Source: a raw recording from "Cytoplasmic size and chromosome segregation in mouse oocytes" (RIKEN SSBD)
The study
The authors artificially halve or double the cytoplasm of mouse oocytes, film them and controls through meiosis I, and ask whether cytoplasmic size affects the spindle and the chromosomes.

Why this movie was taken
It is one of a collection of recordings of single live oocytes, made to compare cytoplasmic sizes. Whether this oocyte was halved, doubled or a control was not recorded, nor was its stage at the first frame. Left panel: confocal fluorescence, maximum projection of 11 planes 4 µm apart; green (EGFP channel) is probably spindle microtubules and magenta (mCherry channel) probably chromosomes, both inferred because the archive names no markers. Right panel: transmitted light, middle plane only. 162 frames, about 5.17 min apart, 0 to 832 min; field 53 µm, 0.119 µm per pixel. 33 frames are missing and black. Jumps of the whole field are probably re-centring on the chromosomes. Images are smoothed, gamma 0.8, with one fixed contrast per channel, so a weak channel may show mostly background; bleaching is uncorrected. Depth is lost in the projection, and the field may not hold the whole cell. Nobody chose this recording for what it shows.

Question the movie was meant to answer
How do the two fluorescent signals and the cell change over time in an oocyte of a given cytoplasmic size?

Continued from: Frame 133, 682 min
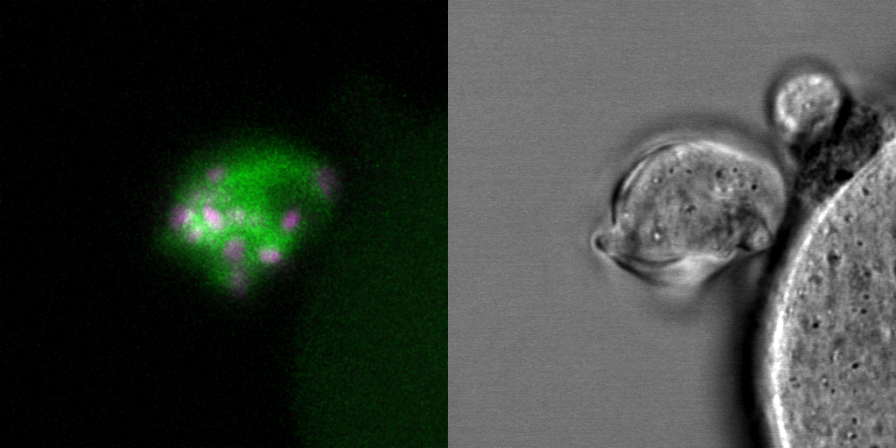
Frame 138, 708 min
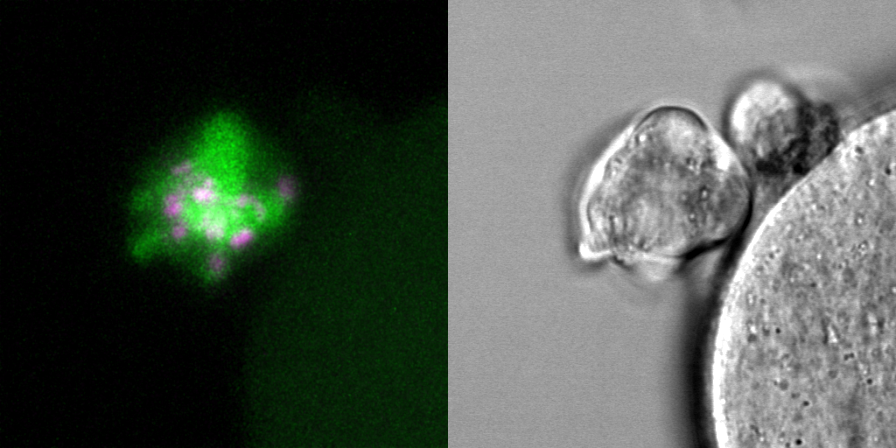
The polar body has resumed reshaping, and a dense, branched EGFP structure now takes form inside it. From 692–698 min an arm of bright EGFP grows from the centre into the upper cortex, which rises into a blunt peak; weaker arms point toward the oocyte and toward the knob on the free side. The centre brightens by about a third between 687 and 708 min, while gaps between the arms stay several times dimmer. Granules are scarce where EGFP is dense, as they were in the meiosis I spindle region. This is probably a three-armed microtubule array, a multipolar spindle or something like one. In another oocyte of this collection the polar body builds a bipolar spindle with a plate, so such assembly is possible in these cells.

By 708 min the cell is narrower and taller, from roughly 23 × 17 to 20 × 20 µm in transmitted light. Microtubules may push out the peak, or actomyosin may squeeze cytoplasm into weaker cortex and draw the array with it; rolling could contribute.

The knob gains clear EGFP by 703–708 min, so it is not an empty fold. Chromosomes stay around the array's centre and below the peak without forming a plate.

A second granular sphere sharpens behind the small one at 698 min, suggesting that the earlier bleb left at least two fragments. The oocyte's chromosomes remain out of view.

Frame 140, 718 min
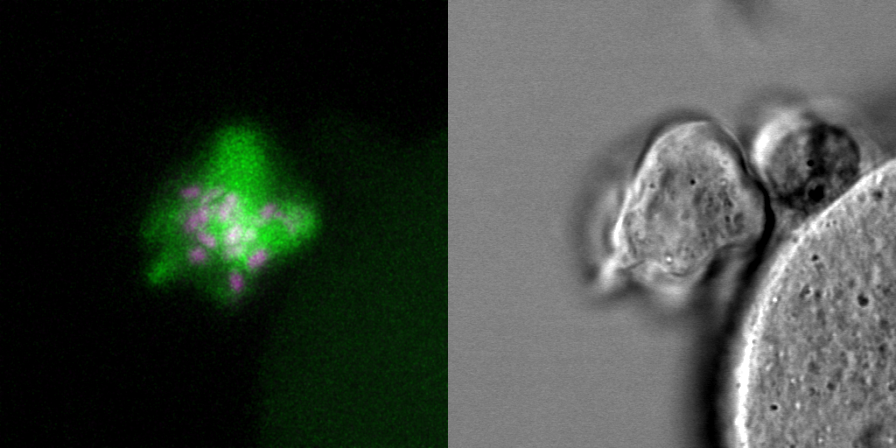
The polar body keeps its branched EGFP structure, and its cortex stays drawn into protrusions that match the arms. The arm facing the oocyte strengthens, and the surface there sharpens into an EGFP-filled corner by 718 min with a hollow beneath it. The chromosome that marked this tip at 708–713 min is no longer distinct there, and the nearest clear one lies several µm behind. Microtubules have probably extended into the tip, pushing it out or following a protrusion made by uneven actomyosin tension, though slight rolling could do the same.

The upper arm and peak persist, and a thinner EGFP strand runs to the knob on the free side, present since 661 min. Blebs in other cells usually retract within minutes, so the knob is better called a stable outpocket.

The narrower transmitted-light outline at 718 min is a focal-plane change, since the EGFP-positive body stays about 21–22 µm across. At least ten chromosome bodies are distinguishable, mostly around the array's centre and more spread on the free side, with no plate. The oocyte's chromosomes remain out of view.

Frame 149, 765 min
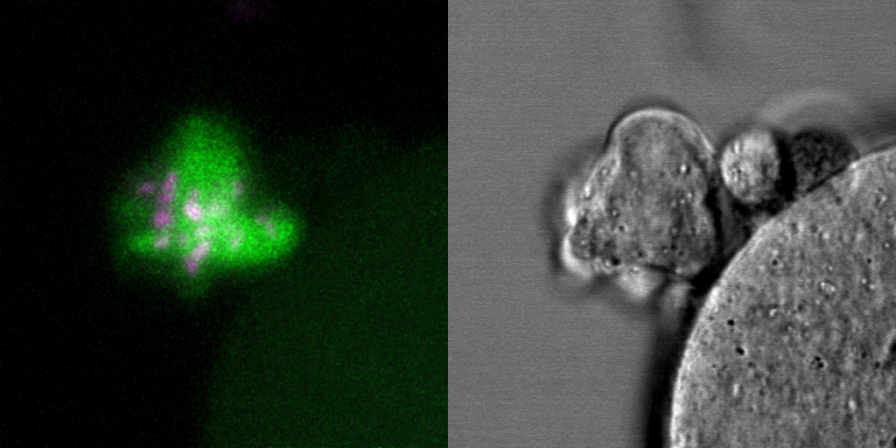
The polar body's branched EGFP structure is rearranging its arms within a steady overall size, with the EGFP-positive body staying about 21–22 µm across. Between 718 and 754 min the arm facing the oocyte strengthens until it is about as bright as the upper one, and the sharp corner there broadens into a blunt lobe aimed lower along the oocyte's surface, filling much of the hollow beneath. The centre stays brightest throughout. This fits a persistent multipolar microtubule array whose arms grow and swing, with cortical actomyosin probably helping to reshape the lobe; rolling or a focal shift could add to it. The sustained EGFP suggests the plasma membrane remains intact.

The knob on the free side loses its distinct outline by 754 min, but the third, dimmer arm still points there and forms a thin EGFP strip by 765 min.

Chromosomes stay around the array's centre, with some in an uneven row on the free side and one or two in the lobe, but no plate. Unlike a bipolar spindle, three arms offer no single equator on which to align.

The two small spheres now lie side by side, confirming separate fragments. The faint mCherry spot far from the polar body lies outside the oocyte, whose own chromosomes remain out of view.

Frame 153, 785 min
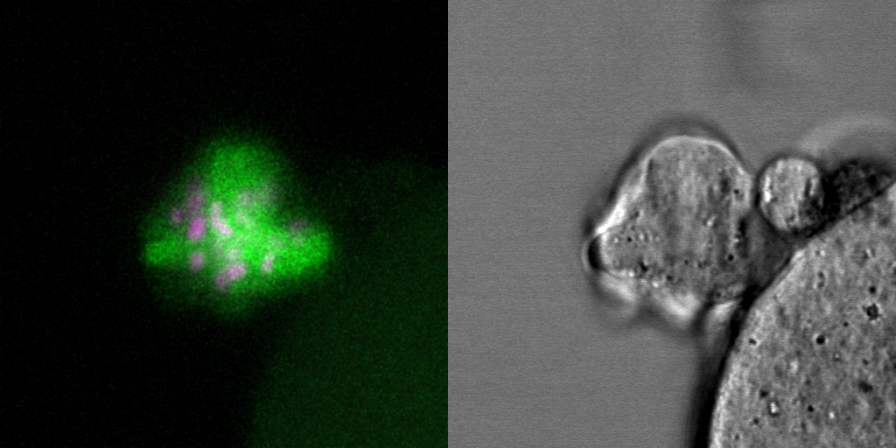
The polar body and its three-armed EGFP structure are almost steady, with only local reshaping of an EGFP-positive body about 22 µm across. All three arms keep nearly the same direction and brightness from 765 to 785 min, so the array has become stable rather than sorting itself into two poles. Through its upper part, transmitted light shows a smooth, granule-poor zone, as expected where packed microtubules exclude organelles.

The peak broadens into a rounder dome, as expected if tension is easing there. On the free side, the thin EGFP strip ends by 785 min in a blunt, bright knob, whose sharp tip in transmitted light is now clearly outlined. Since the arm leading to it hardly changes, a slight roll or refilling of the outpocket may have brought the knob back into profile, and my reading of it as fading at 754 min was premature.

The EGFP-rich lobe fills the wedge beside the oocyte, where transmitted light at 780 min shows a smooth, granule-poor protrusion against its surface. Contact or adhesion may be holding it there, but cytoplasmic continuity cannot be inferred.

The chromosomes barely rearrange, with one or two still in the lobe. They remain discrete, with no plate or evident nucleus, suggesting that they have not decondensed. The oocyte's own chromosomes remain out of view.

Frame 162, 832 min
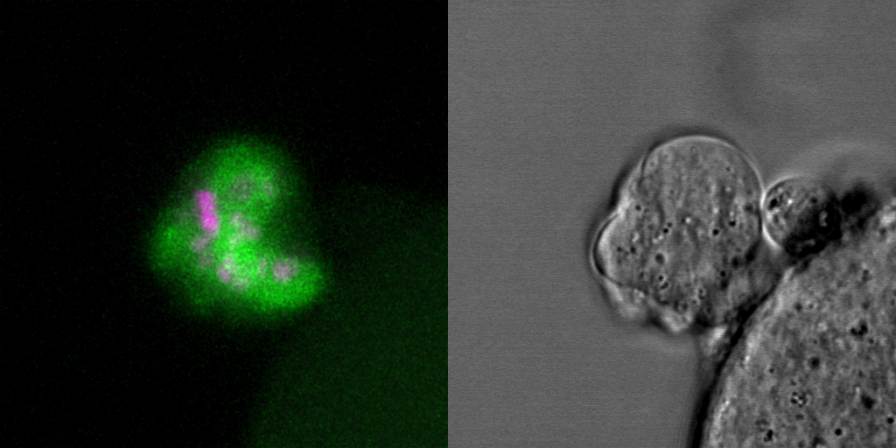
The polar body is relaxing into a smoother, rounder form without dividing, its EGFP-positive body still about 21–22 µm across. The pointed knob on the free side widens into a rounded lobe by 806 min and persists, while the upper dome also rounds out, consistent with falling cortical tension. Granules increasingly occupy the once granule-poor protrusion against the oocyte by 827–832 min, also suggesting cytoplasmic inflow, though focus varies.

The three-armed EGFP structure outlasts this rounding. At 832 min its centre and all three arms are still bright, the arm to the free side being the weakest, so the probable microtubule array neither disassembles nor becomes bipolar.

Several free-side chromosomes draw together from 801 min and end as a bright rod about 5–7 µm long, probably a clump or overlapping neighbours. The bodies in the dome look pale and round at 816 and 832 min but bright and compact at 806 and 827 min, so their paleness is a change of focus rather than decondensation. The other bodies stay about as bright as before. The chromosomes therefore probably remain condensed, with no sign of nuclei re-forming and no anaphase, as if the polar body were held in an M-phase-like state.

The oocyte's own chromosomes never return to view, so its meiosis II outcome remains unknown.

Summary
This oocyte completes meiosis I with an acentriolar spindle, probably marked by EGFP, that sorts chromosomes, probably marked by mCherry. Its nucleus, with chromatin around the nucleolus, breaks down at about 57–67 min, and microtubules enter the nuclear space almost at once. Bivalents form a shell around a round mass that nears the cortex, from about 18 to 7 µm by 212 min, before it elongates into a bipolar spindle at about 233–253 min. A belt of stretched bivalents forms by 305–326 min, then spreads out in projection. Homologs begin to part between 444 and 450 min, presumably through APC/C and separase. The two sets go from 18 to 28 µm apart at 460–470 min while the EGFP-dense spindle keeps its length, and a furrow pinches it from 475 min. The polar body appears separated by 543 min, though abscission itself is not resolved. The oocyte's remaining chromosomes scatter around new microtubules without an interphase nucleus, then leave the imaged depth by 620 min. The polar body folds and lobes, probably through cortical actomyosin. From about 698 min it holds a dense, three-armed EGFP structure, probably a multipolar microtubule array, to the end. Its chromosomes stay discrete or clumped, and no plate, bipolar spindle or division is seen.

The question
Partly answered. The signals follow one course: chromatin around the nucleolus with diffuse EGFP (0 min), bivalents around microtubules (109–176 min), a bipolar spindle (253–357 min), anaphase (450–470 min), polar body formation (475–543 min) and a branched EGFP array in the polar body (698–832 min). Anaphase begins about 6.3–6.6 h after nuclear breakdown. The cell bulges around its spindle before anaphase, rounds up as homologs separate, then extrudes a polar body. The effect of cytoplasmic size is not answered: the size class is unrecorded and the oocyte exceeds the field. Projection hides alignment, and after 620 min only the polar body's chromosomes can be followed.

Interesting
1. Anaphase begins from bivalents that look scattered at 444 min. Many are sharp in one transmitted-light plane at 398–434 min, as for a belt or plate seen nearly face-on, so real misalignment is only a low-confidence reading; the long spindle outline keeps both open. Test with finer z-stacks, kinetochore and Mad2 markers, and chromosome counts afterwards.

2. The polar body builds a three-armed EGFP structure whose arms end at its cortical protrusions and whose dense parts hold few granules. A multipolar spindle is the likely reading, with moderate confidence, since another polar body in this collection makes a bipolar spindle with a plate. Whether the arms push the cortex out is a guess. Test with tubulin and pole-marker staining, brief nocodazole, and myosin inhibition.

3. The polar body's chromosomes show no lasting decondensation: bodies that look pale at 816 and 832 min are bright and compact at 806 and 827 min, which points to focus. It may stay in an M-phase-like state for almost five hours, with moderate to low confidence. Test with a lamin or nuclear-import marker, a CDK1 sensor and a viability dye.

